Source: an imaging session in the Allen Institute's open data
# A motor cortex neuron earns water with a burst it already had

About every two seconds, one neuron in the motor cortex of this mouse fired a short burst. Often a second neuron joined it within a tenth of a second. Sometimes, a little later still, so did a third. The sequence was running while the mouse sat with no task to do. Then the third neuron was put in control of a water spout.

Within eight minutes that neuron roughly doubled its bursting, mostly during trials, which looks like the rapid learning this task is known for. But it had first fallen to less than half its resting rate. The doubling only brought it most of the way back, and later partly faded. The first neuron kept its average pace. What changed was how often its bursts were followed by the rest of the sequence.

## The circuit and the task

Layer 2/3 of motor cortex combines input from sensory cortex and thalamus with its own recurrent activity, and feeds the deeper layers that send commands out of the cortex. It is usually hard to say what one of its cells contributes to behaviour. A brain-computer interface settles that by decree: one "conditioned" neuron moves something, and the animal must find a way to activate it. In a 2026 preprint on this task, Daie and colleagues report that conditioned neurons raise their activity about 2.2-fold within 40 trials, that most neighbours change little, and that local connectivity changes with learning.

Here, 34 hand-picked cells were imaged 150 µm deep in primary motor cortex, 58 times a second, in a water-restricted, nine-month-old female mouse. They carried the calcium indicator XCaMP-G. The records do not establish their cell type or how much training the mouse had had. She sat head-fixed in a tube, so there was no running.

After 103 seconds of recorded rest came 86 trials in fifteen minutes. Each began with a tone. The brighter the conditioned neuron, the faster the spout advanced along its 7 mm track. If it arrived within ten seconds, a lick released water. The mouse scored 70 such hits. After each, the spout stayed for three seconds and then until the neuron was briefly quiet, withdrawing about 0.7 seconds before the next tone. The difficulty was changed six times, so that the activity needed to deliver the spout varied threefold.

A "burst" below means a fluorescence peak at least 40% above a cell's usual level, which probably reflects several spikes. Most cells seldom produced one: 22 of the 34 had fewer than two a minute. The conditioned neuron had 109 during the task, with a median size of 93% and a typical width of 0.6 seconds.

## The conditioned neuron came late in an existing sequence

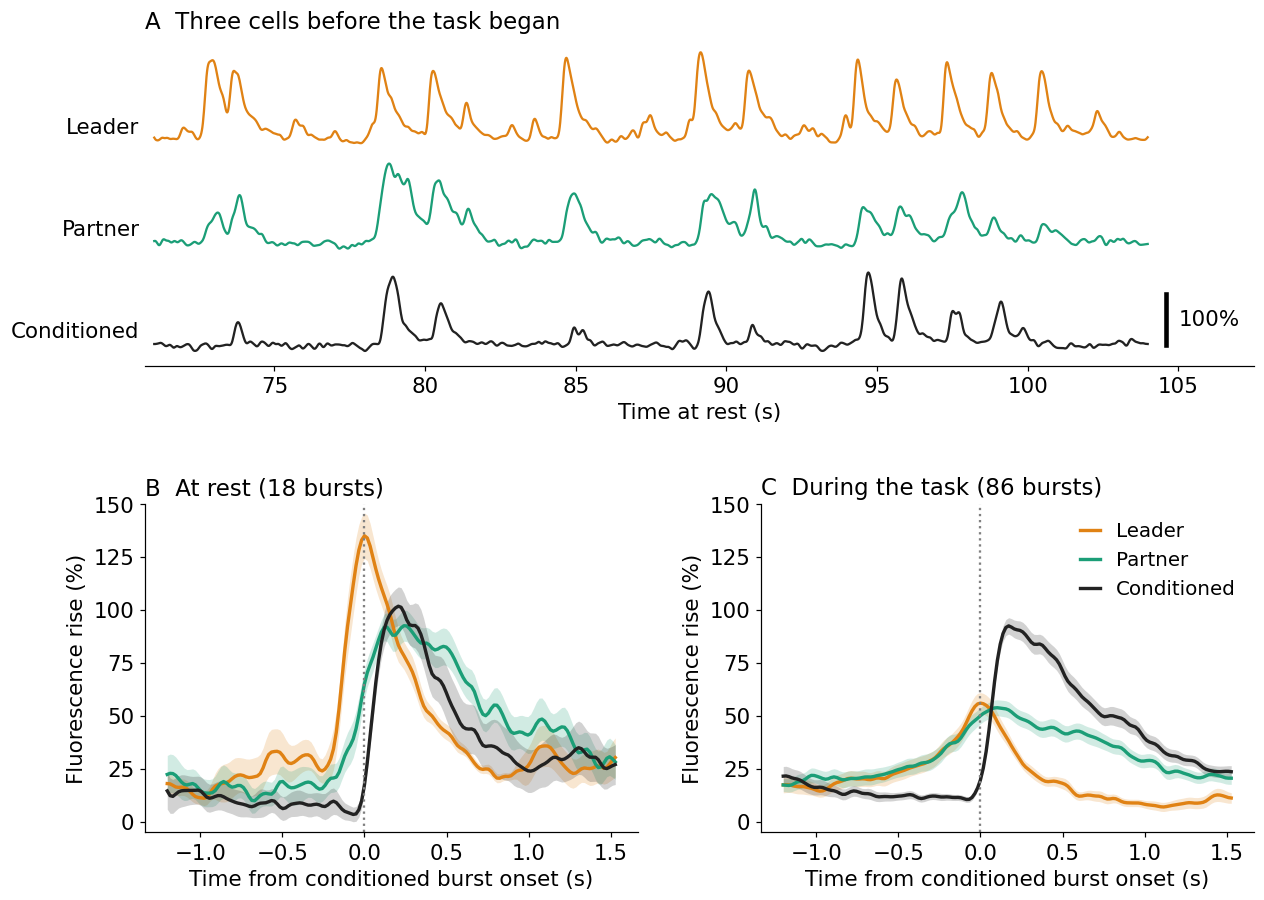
Call the two earlier cells the leader and the partner. At rest, the conditioned neuron produced 18 bursts that were well separated from its previous one. The leader had just fired before 16 of them, and the partner also before 16. Chance would give about a quarter. The leader began a median of 0.17 seconds ahead of the conditioned neuron, and the partner 0.08 seconds ahead.

The order survived into the task, more loosely. The leader accompanied 57% of 86 well-separated bursts, against 25% by chance, and began 0.22 seconds ahead. The partner accompanied 52%, against 13% by chance, and began 0.17 seconds ahead. Both together accompanied only about a third, down from four-fifths at rest. The three are distinct cells. Each often fired without the others, they shared no frame-to-frame noise, and brain movement explained no more than about 4% of the variance of any of them.

A wider group took part too. Nine other cells brightened by more than 10% with the conditioned neuron's bursts at rest, and twelve during the task. The cells that joined most strongly at rest tended to do so in the task, with a correlation of 0.70 across the 33 neighbours. The typical neighbour rose by only a few percent, which could be stray light from surrounding axons and dendrites.

The delays are far too long for a single synapse, so the sequence is probably not a chain of three connected cells. More likely, a shared input builds over a few hundred milliseconds and recruits cells one after another, reaching the conditioned neuron only when it is strong or long enough. The task then rewarded a pattern the circuit could already make. Monkeys adapting to an interface over hours likewise reuse existing patterns (Golub and colleagues, 2018).

## Early water often needed no burst

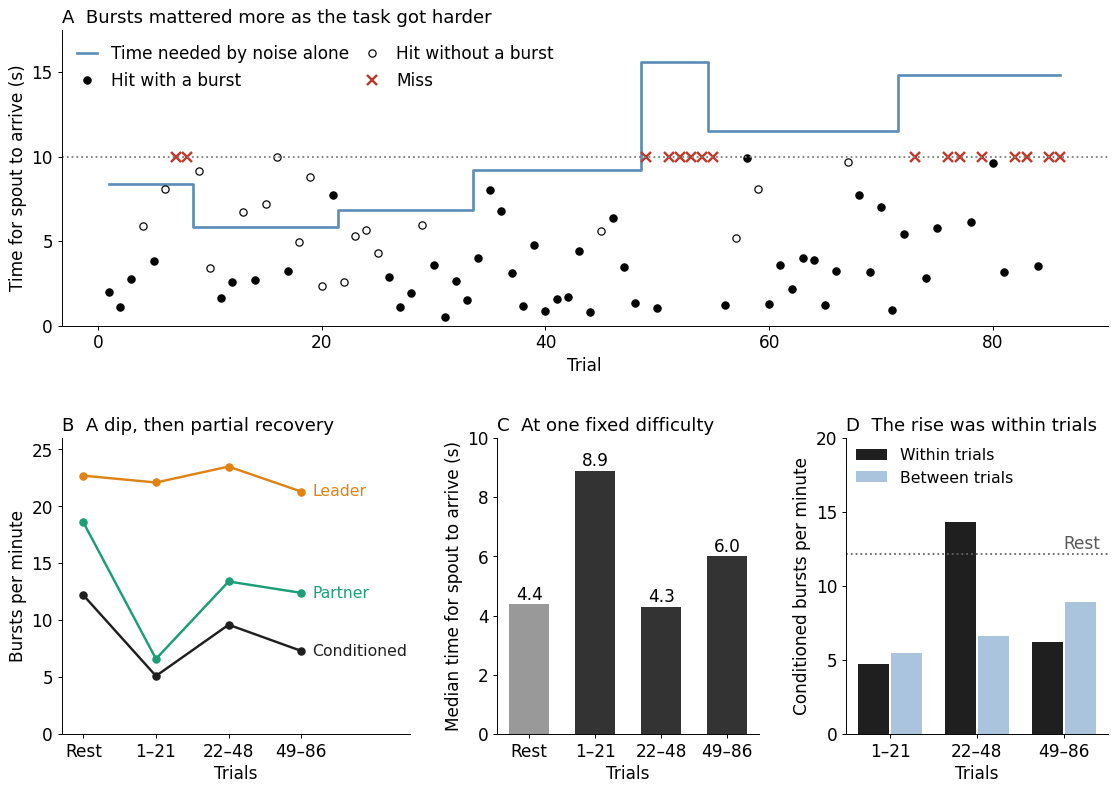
The spout began to move as soon as the conditioned neuron's signal exceeded a level close to its baseline. Upward flickers of measurement noise pushed it forward, and downward flickers did not pull it back. At the settings of the first 48 trials, noise around the cell's average baseline would deliver the spout in about 6 to 9 seconds, inside the time limit. At the later settings it would take 11 to 16 seconds.

Accordingly, 15 of the 31 hits in the first 33 trials came without a burst, compared with 4 of the 39 hits afterwards. Counting smaller peaks, down to 25%, leaves ten early hits without a burst and at most one late one. Brief freezes of the control signal supplied about a quarter of the spout's travel on hits without a burst.

When the neuron did fire, it usually settled the trial. Of 51 hits with bursts, 43 needed just one, and the spout arrived a median of 0.55 seconds after the last burst began. These trials took a median of 3.1 seconds, against 5.9 for hits without a burst. Only 2 of the 16 misses contained one.

The early success rate therefore says little about control of the neuron. A burst at first bought mainly a shorter wait, and only later decided whether water came at all. Any learning driven by reward would have had a weak signal to work with at the start.

## Activity fell, then climbed back towards its resting rate

The conditioned neuron burst 12.2 times a minute at rest. It fell to 5.1 in the first 21 trials, rose to 9.6 in trials 22 to 48, and averaged 7.3 thereafter. Time spent licking does not explain the dip, since the early rate between licking bouts was only 4.0. The rise is modest evidence by itself (p = 0.04, with the periods chosen after seeing the data).

The partner, which had no control over the spout, changed more clearly. It went from 18.6 bursts a minute at rest to 6.6, then 13.4, then 12.4 (p = 0.001 for the rise). Between the early and middle trials, the partner and the conditioned neuron gained the most average fluorescence of all 34 cells, 10 and 8 percentage points. The median cell gained almost nothing. The change was thus selective, but it was not confined to the rewarded cell.

The leader averaged between 21 and 24 bursts a minute in all four periods, although it almost stopped for 35 seconds in the task's first minute. Its bursts were followed by a conditioned burst 49% of the time at rest, 10% in the early trials (little above coincidence), 28% in the middle and 16% late.

The neuron's output can be put on a common scale by asking how fast it would have moved the spout at one fixed difficulty. Early activity would have needed a median of 8.9 seconds, and mid-session activity 4.3. Resting activity would have needed 4.4. Played through the session's actual settings, the resting neuron would have earned about 82 rewards, where the working one earned 70.

Two readings fit. Reward may have strengthened the input shared by the partner and the conditioned neuron. Alternatively, the start of the task may have put a thirsty mouse into a still, spout-focused state that suppressed the sequence, and this wore off. This session cannot settle which.

Two cautions also apply. The resting sample is short, and conditioned neurons are chosen for being active, which may inflate the resting rate. And nearly half of the neuron's mid-session gain in fluorescence was a lift in its baseline between bursts, which could be weak firing, background light or drift.

## For a few minutes, bursts gathered within trials

A neuron under skilled control might be expected to fire when it can move the spout and keep quiet otherwise. This one leaned that way only for a while. From the early to the middle period, its rate within trials tripled, from 4.7 to 14.3 bursts a minute (p = 0.004). Its rate between trials barely moved, from 5.5 to 6.6. In trials 34 to 48, all hits, it reached about 18 a minute within trials, though on too few bursts to be reliably above rest. From trial 49 the preference was gone, with 6.2 a minute within trials and 8.9 between.

The bursts were only loosely timed. Neither this cell nor any other brightened reliably in the half second after the tone, although the partner had already risen as the spout withdrew. Activity following the real tones would deliver the spout in an average of 5.3 seconds, against 5.8 from randomly chosen quiet moments nearby (p = 0.03).

A rise concentrated in trials is what learning would produce, but a pause after each winning burst could also create the contrast. Either way, the circuit seems to have set the likelihood of a burst more than its moment. With ten seconds allowed and one burst usually enough, that served well at moderate difficulty.

## The leader stops for licking and answers the departing spout

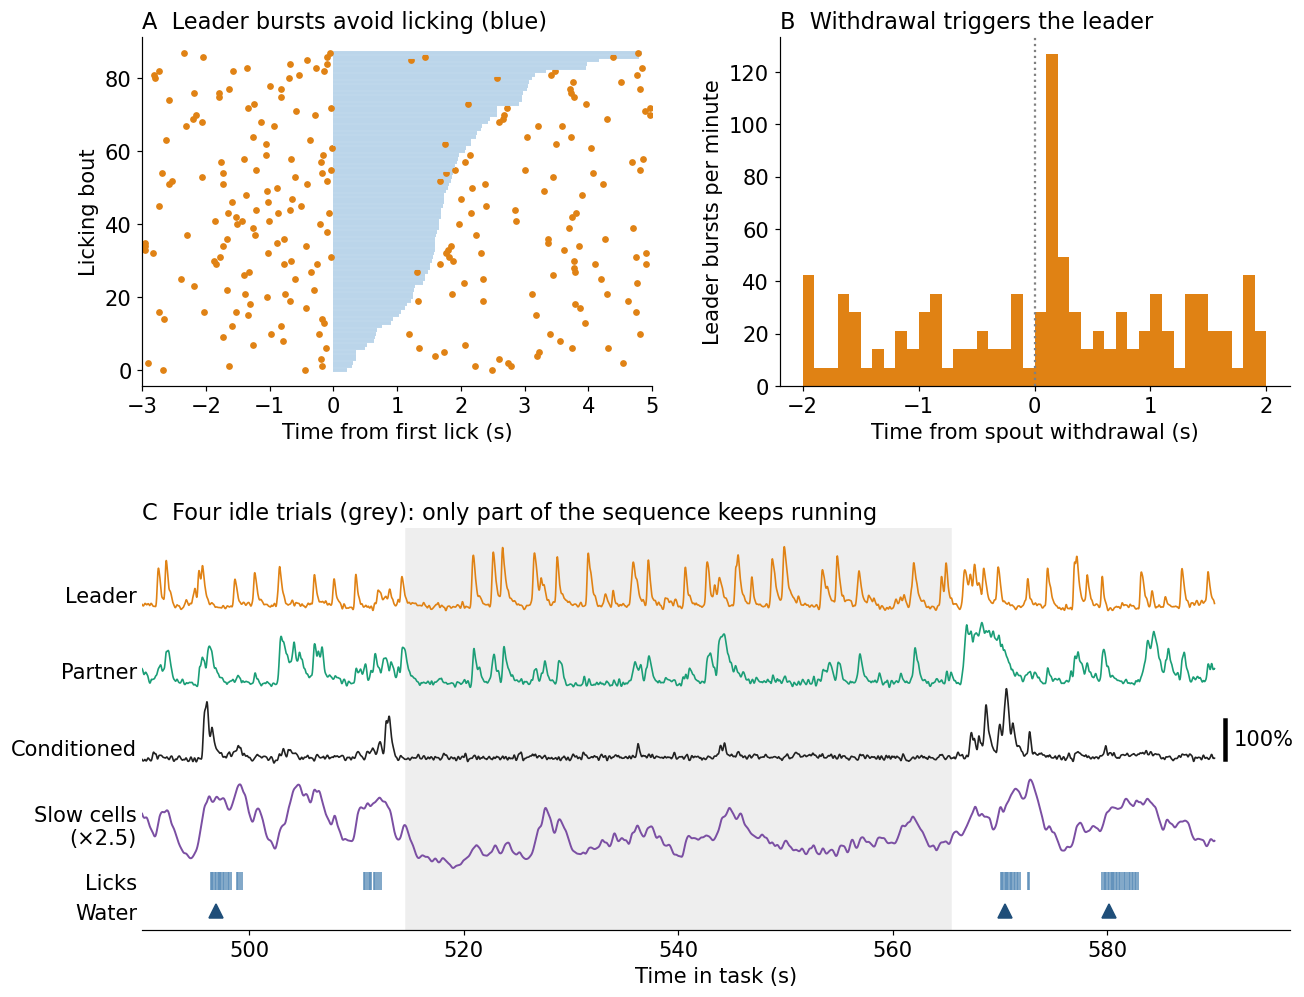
The leader was the busiest cell, with 329 bursts during the task. They were brief, about 0.33 seconds wide, and fairly uniform in size. The median interval was 2.2 seconds both at rest and in the task. It was not a strict rhythm: the middle half of task intervals ran from 1.4 to 3.5 seconds.

The leader nearly shut off during licking. It burst 26 times a minute outside licking bouts and 4 times a minute within them, giving 10 bursts where chance predicts 56. The partner was suppressed similarly, from 13 to about 2 a minute. The brain shifted slightly during licking, but the leader kept firing through equal shifts at other times.

When the spout withdrew before a new trial, the leader fired within 0.4 seconds on 34 of 85 occasions, against about 12 by chance, with a median delay of 0.15 seconds. The partner followed half of these bursts. The conditioned neuron followed only four, though withdrawal usually waited for it to be quiet. The leader also fired around the first lick on 11 of the 19 hits that lacked a conditioned burst, against about six by chance.

A cell that fires every few seconds, reacts to a moving object and pauses during drinking may be signalling the onset of some small action, such as a sniff, a whisk or a shift of the paws. This is a guess, because the session's face video was not available. Movement signals are widespread in the mouse brain and especially strong in motor regions (Wang and colleagues, 2025). Whisking is not an obvious fit, however: in whisker motor cortex, layer 2/3 cells mostly reduce their firing as whisking starts (Sreenivasan and colleagues, 2016).

## When the task became hard, the sequence stopped short

At trial 49 the required activity abruptly rose 1.85-fold. The conditioned neuron did not rise to meet it, and the mouse missed six of the next seven trials. Through the last four of these, a span of 51 seconds, there was no lick and no conditioned burst. Yet the leader fired 22 times and the partner 13, at their usual task rates.

This shows that activity in the two earlier cells is not sufficient to recruit the third. Nor did the size of the leader's burst decide the matter. Across the task it was about 90% whether or not the conditioned neuron followed.

Three other cells, whose fluorescence swelled and faded over seconds, dimmed during the lull. They sat 14 to 32 percentage points below their level between licking bouts in the preceding successful trials. They may reflect engagement or posture, although brain movement could account for about half of the drop. Their level did not predict which leader bursts would be followed by the conditioned neuron.

The difficulty was eased at trial 55. The conditioned neuron resumed between trials, before any new water had come, and the next 16 trials were all hits. When the difficulty went up again for the last 15 trials, the mouse hit only seven. Bursting slipped from 10.1 to 7.0 a minute, a change within chance.

One plausible mechanism is that the conditioned neuron needs a second input, related to vigour or arousal, which weakens when rewards stop. Cause and effect are tangled, though, because a silent neuron itself produces misses. An equally long silence occurred early in the session, and the final misses could also reflect satiety or fatigue.

## Drinking has its own pattern

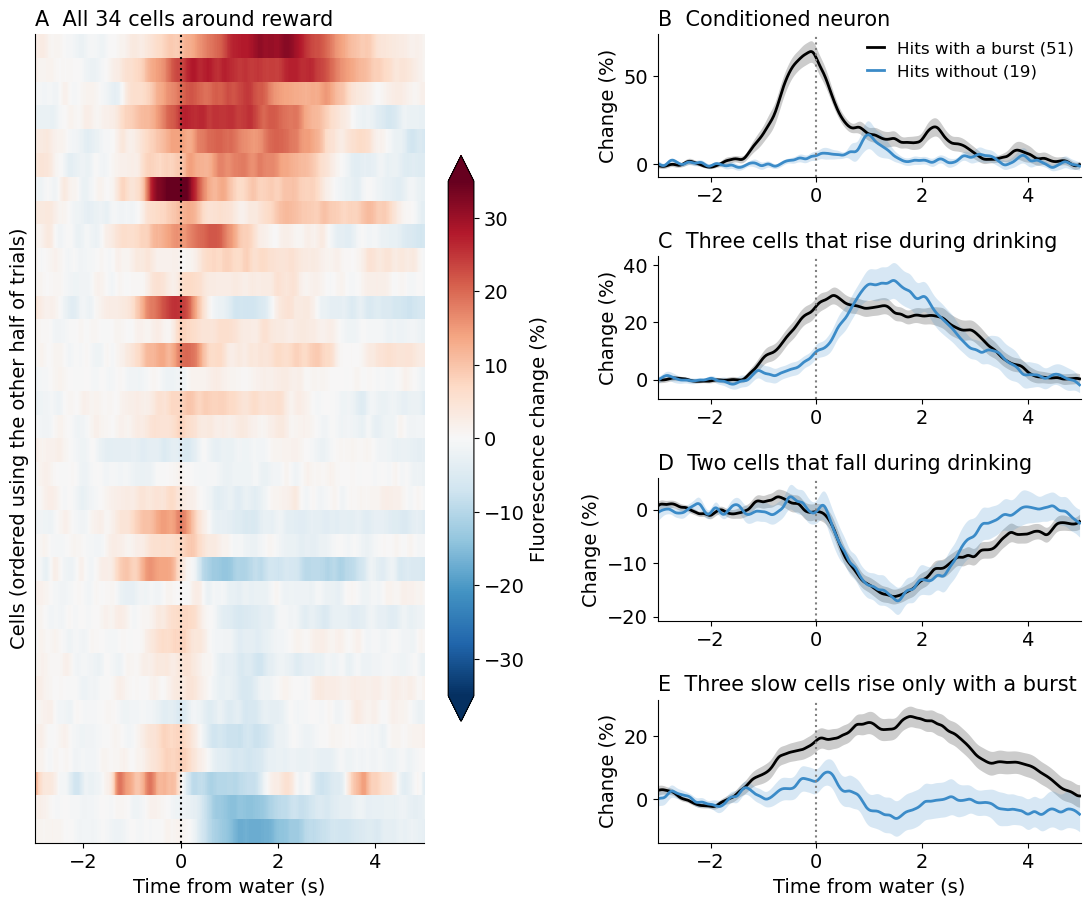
In the 0.7 seconds before water arrived, 24 of the 34 cells brightened and one dimmed. The brightening came mostly on hits with a burst, and may include stray light. Afterwards the population divided. From 0.8 to 2 seconds after the water, 16 cells were above their earlier level and 8 were below it, though only about ten changed by more than 10%. This pattern correlated at 0.96 between alternate rewards, and at about 0.7 between hits with and without a burst.

Three strongly responding cells rose by an average of 24% during drinking after hits with a burst, and by 32% after hits without one. Before the water they differed the other way, 19% against 5%, so they took part in the burst event as well. Two other cells ignored the burst entirely. They fell by 15% on both kinds of trial, reaching a trough about 1.5 seconds after the water. To dim this much, they were probably firing steadily beforehand. The three slow cells, by contrast, rose 24% after hits with a burst and not at all after the others, when they were already brighter.

The conditioned neuron was itself partly tied to licking. Unlike the leader and partner, it kept firing during bouts, at 8.6 bursts a minute against 7.0 outside them. It also fired near the start of 9 of the 20 bouts that began between trials, where chance gives two or three. Licking could start without it, but its bursts may accompany a movement that often leads into licking.

The brain moved by about 2 µm during drinking. Allowing for this removed up to a quarter of the three rises, and a tenth and a third of the two falls. It removed half or more of the slow cells' response, and the smallest responses may be artefacts.

Drinking therefore seems to switch this patch of cortex into a different state, in which one group is driven for seconds while tonic cells and the early members of the sequence are suppressed. Input related to mouth movements, acting partly through local inhibition, would explain this. Licking and water usually came together, so a reward signal cannot be told from a motor one.

## What this one session suggests

In this mouse, the conditioned neuron was a late and optional member of a recurring event that predated the day's task. The start of the event kept a steady average rate. Its later stages weakened when the task began and partly recovered as performance improved. The conditioned neuron favoured trials for a few minutes, then faltered when the task became hard.

Three cells picked from a small, hand-chosen sample cannot show how general this is. They do show that a neuron can double its bursting during conditioning without its overall rate exceeding that at rest. If the shared-input idea is right, stimulating the leader alone should seldom recruit the conditioned neuron, and video should reveal a small movement with each leader burst that is larger or longer when the conditioned neuron joins in.

